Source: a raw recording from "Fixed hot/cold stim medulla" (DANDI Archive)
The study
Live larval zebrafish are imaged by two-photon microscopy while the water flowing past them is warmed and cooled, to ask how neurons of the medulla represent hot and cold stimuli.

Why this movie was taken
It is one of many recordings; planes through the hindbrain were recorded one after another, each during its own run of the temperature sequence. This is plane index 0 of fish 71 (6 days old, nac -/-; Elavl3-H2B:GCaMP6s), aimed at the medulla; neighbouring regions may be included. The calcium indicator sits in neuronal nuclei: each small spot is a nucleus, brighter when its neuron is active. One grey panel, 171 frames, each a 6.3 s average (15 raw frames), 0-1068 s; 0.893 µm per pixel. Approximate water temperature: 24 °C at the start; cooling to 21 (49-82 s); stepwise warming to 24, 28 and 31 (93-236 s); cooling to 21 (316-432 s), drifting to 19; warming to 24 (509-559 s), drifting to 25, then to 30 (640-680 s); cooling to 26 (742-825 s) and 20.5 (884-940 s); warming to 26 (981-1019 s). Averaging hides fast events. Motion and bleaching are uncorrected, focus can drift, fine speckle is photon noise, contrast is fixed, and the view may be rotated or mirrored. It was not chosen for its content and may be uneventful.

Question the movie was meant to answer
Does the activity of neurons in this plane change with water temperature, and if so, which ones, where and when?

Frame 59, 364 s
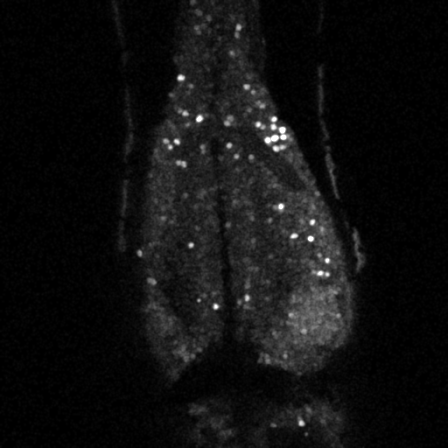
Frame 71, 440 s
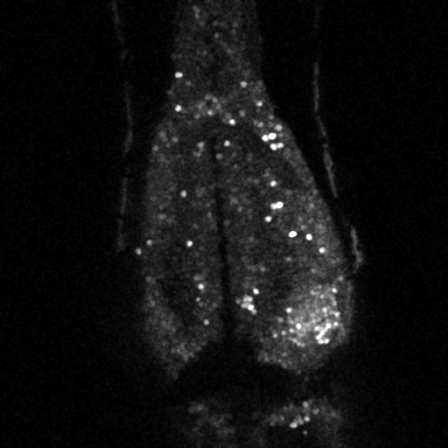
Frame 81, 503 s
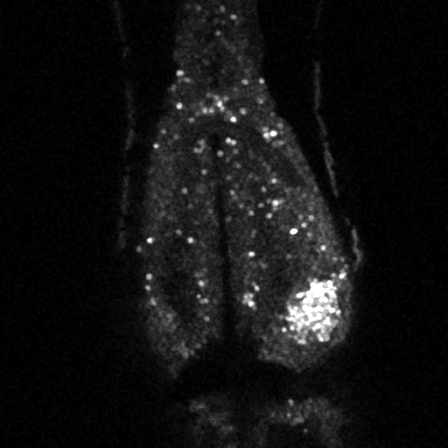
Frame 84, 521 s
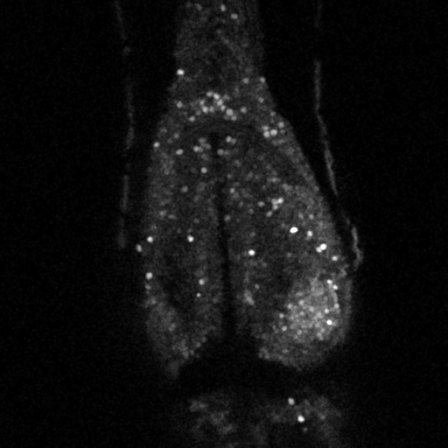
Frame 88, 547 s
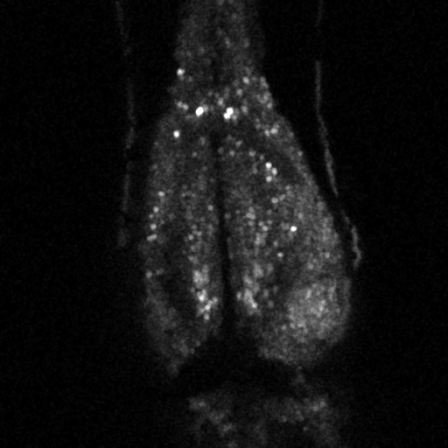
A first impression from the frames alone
Caudolateral neurons respond to the same temperature differently depending on thermal history. Seen: about ten nuclei build up during cooling from about 31 °C (333-427 s) and again from about 30 °C (773-898 s), staying bright in the hold near 24.5-26 °C. At 578-609 s, at 24-25 °C reached from cold, only about the pair is bright. They thin in deep cold. Inference: the cells may report loss of heat, carry a memory of recent warmth, or adapt very slowly. Persistence through a slowly drifting hold is unusual for a pure rate detector. Temperature-linked tissue movement remains the main rival.

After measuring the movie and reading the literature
Hindbrain cells whose cooling response depends on history
In one fish larva, five neighbouring hindbrain neurons brightened in both of the two long coolings from warm water and faded in deep cold, yet were dark on one of two occasions when the water reached about 24 °C by warming from cold.

Two decisive tests are missing: approaching one temperature from both sides in random order, and depth-corrected imaging. What follows concerns five nuclei in one plane of one fish.

These five, beside the dark arch of the caudal hindbrain, brighten in both long coolings from about 30 °C, crossing half-maximum at 28-30 °C, and fade in the cold. Near 24-26 °C they average 138-216 in the second cooling but 39-59 when that temperature is reached after long cold, while a neighbouring pair stays lit. The first reader's ten nuclei reduce to five that repeat fully, and the supposed hold was still slowly cooling while the cells declined.

Direction is not the whole rule. Of two visits to about 24 °C from below, one was dark and one partly lit (98). Of four cooling ramps, two gave strong activation, one from 24.1 °C gave a brief rise, and one from 24.5 to 20.5 °C gave only a fall.

The main rival is movement. Tissue drift follows heating rate, texture alone predicts much of the signal (R2 0.72), and fish 88 visibly changes plane; its look-alikes are discarded. Here the arch keeps its shape, and texture is unchanged across the first onset while brightness more than doubles. A plane-matched test supports history: frames 22 and 99, closer in texture than ordinary neighbours, give 92 against 48, and a pair with the temperature order reversed gives 93 against 48. Both members of those pairs were reached from cold, so they show that past exposure matters, not that cooling direction does. The reader's own warm-versus-cold comparison is less well matched in depth.

A fall below a one-minute average, gated near 23 °C, fits best (R2 0.88), but a drift-based model predicts the second half almost equally (0.71 against 0.73). The mechanism is untested, and slower adaptation is not separable, since the cells were already on at the start.

Processing cannot easily have produced this. Averaging 15 raw frames (6.3 s) and fixed contrast hide fast events and compress bright values, but not differences lasting over a minute. It is a single plane, not a projection, so depth shifts remain the one recording fault that could contribute. The whole recording was used.

No other opened movie repeats it (0 of 5), and selective-nucleus counts do not exceed time-shifted controls. The nearest opened work is PMC8374708, mouse spinal neurons with adapting responses to innocuous cooling; mouse cortex also encodes cooling as change. What is left is a place, in zebrafish hindbrain, and silence in deep cold. The likeliest zebrafish precedents could not be opened.

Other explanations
1. Depth or focus change with temperature: about 20% as a major contributor to the warm-versus-cold comparison, about 5% as the whole cause. For: y-drift follows heating rate (r 0.74) and the core (r -0.64); texture alone R2 0.72; fish 88 visibly changes plane. Against: the arch keeps its shape here; stable texture at onset; plane-matched difference. With f139 as reference, active frames at r 0.877-0.933 show 122-225 while silent frames at r 0.922-0.932 show 44-63. Silent f76 (64) matches active f142 (152) at r 0.944.

2. Temperature tuning with lag up to 60 s: under 5%. R2 0.17.

3. Cooling rate alone, no gate: about 10%. Drop-below-average alone gives R2 0.56; the core falls 157 to 46 during the 24.5 to 20.5 °C cooling.

4. Slow adaptation or memory over minutes: about 15%, not separable from the 60 s model. The core was already on at 0 s (158), with unknown prior exposure, so lingering adaptation could explain the early partly-on visit.

5. Swim-related activity: about 3%; behaviour was not available.

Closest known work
Nearest opened: PMC8374708, mouse lamina I projection neurons. Same: responses to innocuous cooling, commonest threshold 27 °C, that decline when cold is held. Differs: mammal, spinal cord, 2 °C/s ramps, responses that grow down to about 4 °C rather than switching off.

PMC9946826 (opened): mouse cortex. Same: cooling encoded as size of change, reported as consistent with afferent and spinal work. Differs: cortex, stimuli of seconds.

PMC12151342 (passages): larval zebrafish, same indicator, mixed thermal/motor neurons; no matching result in the passages read.
PMC13171105 (passages): mouse cold-selective lamina I neurons; says cold afferents adapt.
PMC12222022 (passages): mouse trigeminal heat coding.
PMC5985529 and PMC10849084: likeliest zebrafish precedents, could not be opened.

Left as new: only the place (a caudal hindbrain cluster in larval zebrafish) and the silence in deep cold during slow ramps, in one fish.

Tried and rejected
- Population count: strictly selective nuclei numbered 10 of 319 (this movie), 0 of 526 (fish 71 plane 4), 1 of 359 (fish 71 plane 14), 0 of 671 (fish 62), 7 of 430 (fish 88), 0 of 708 (fish 76). The reverse pattern numbered 5, 9, 1, 9, 10, 0. Circularly shifted traces gave means of 4.3, 4.5, 5.3, 8.3, 6.1, 1.1 and maxima of 37, 35, 65, 76, 47, 12, so no count is significant. My first draft misquoted these null values; they are corrected here.
- Fish 88 replicate: 3 of its 7 nuclei lie on the flanks. Rejected: texture correlation between the two 25 °C epochs is 0.395 there, against 0.887 here.
- Loose criterion: 51 nuclei in fish 71 plane 4, mostly cold-active or focus-shifted by eye.
- Left flank of this plane: 1 of 14 nuclei similar (169,143).
- First lagged-band fit ran to a meaningless 468 s; refitted with bounds.

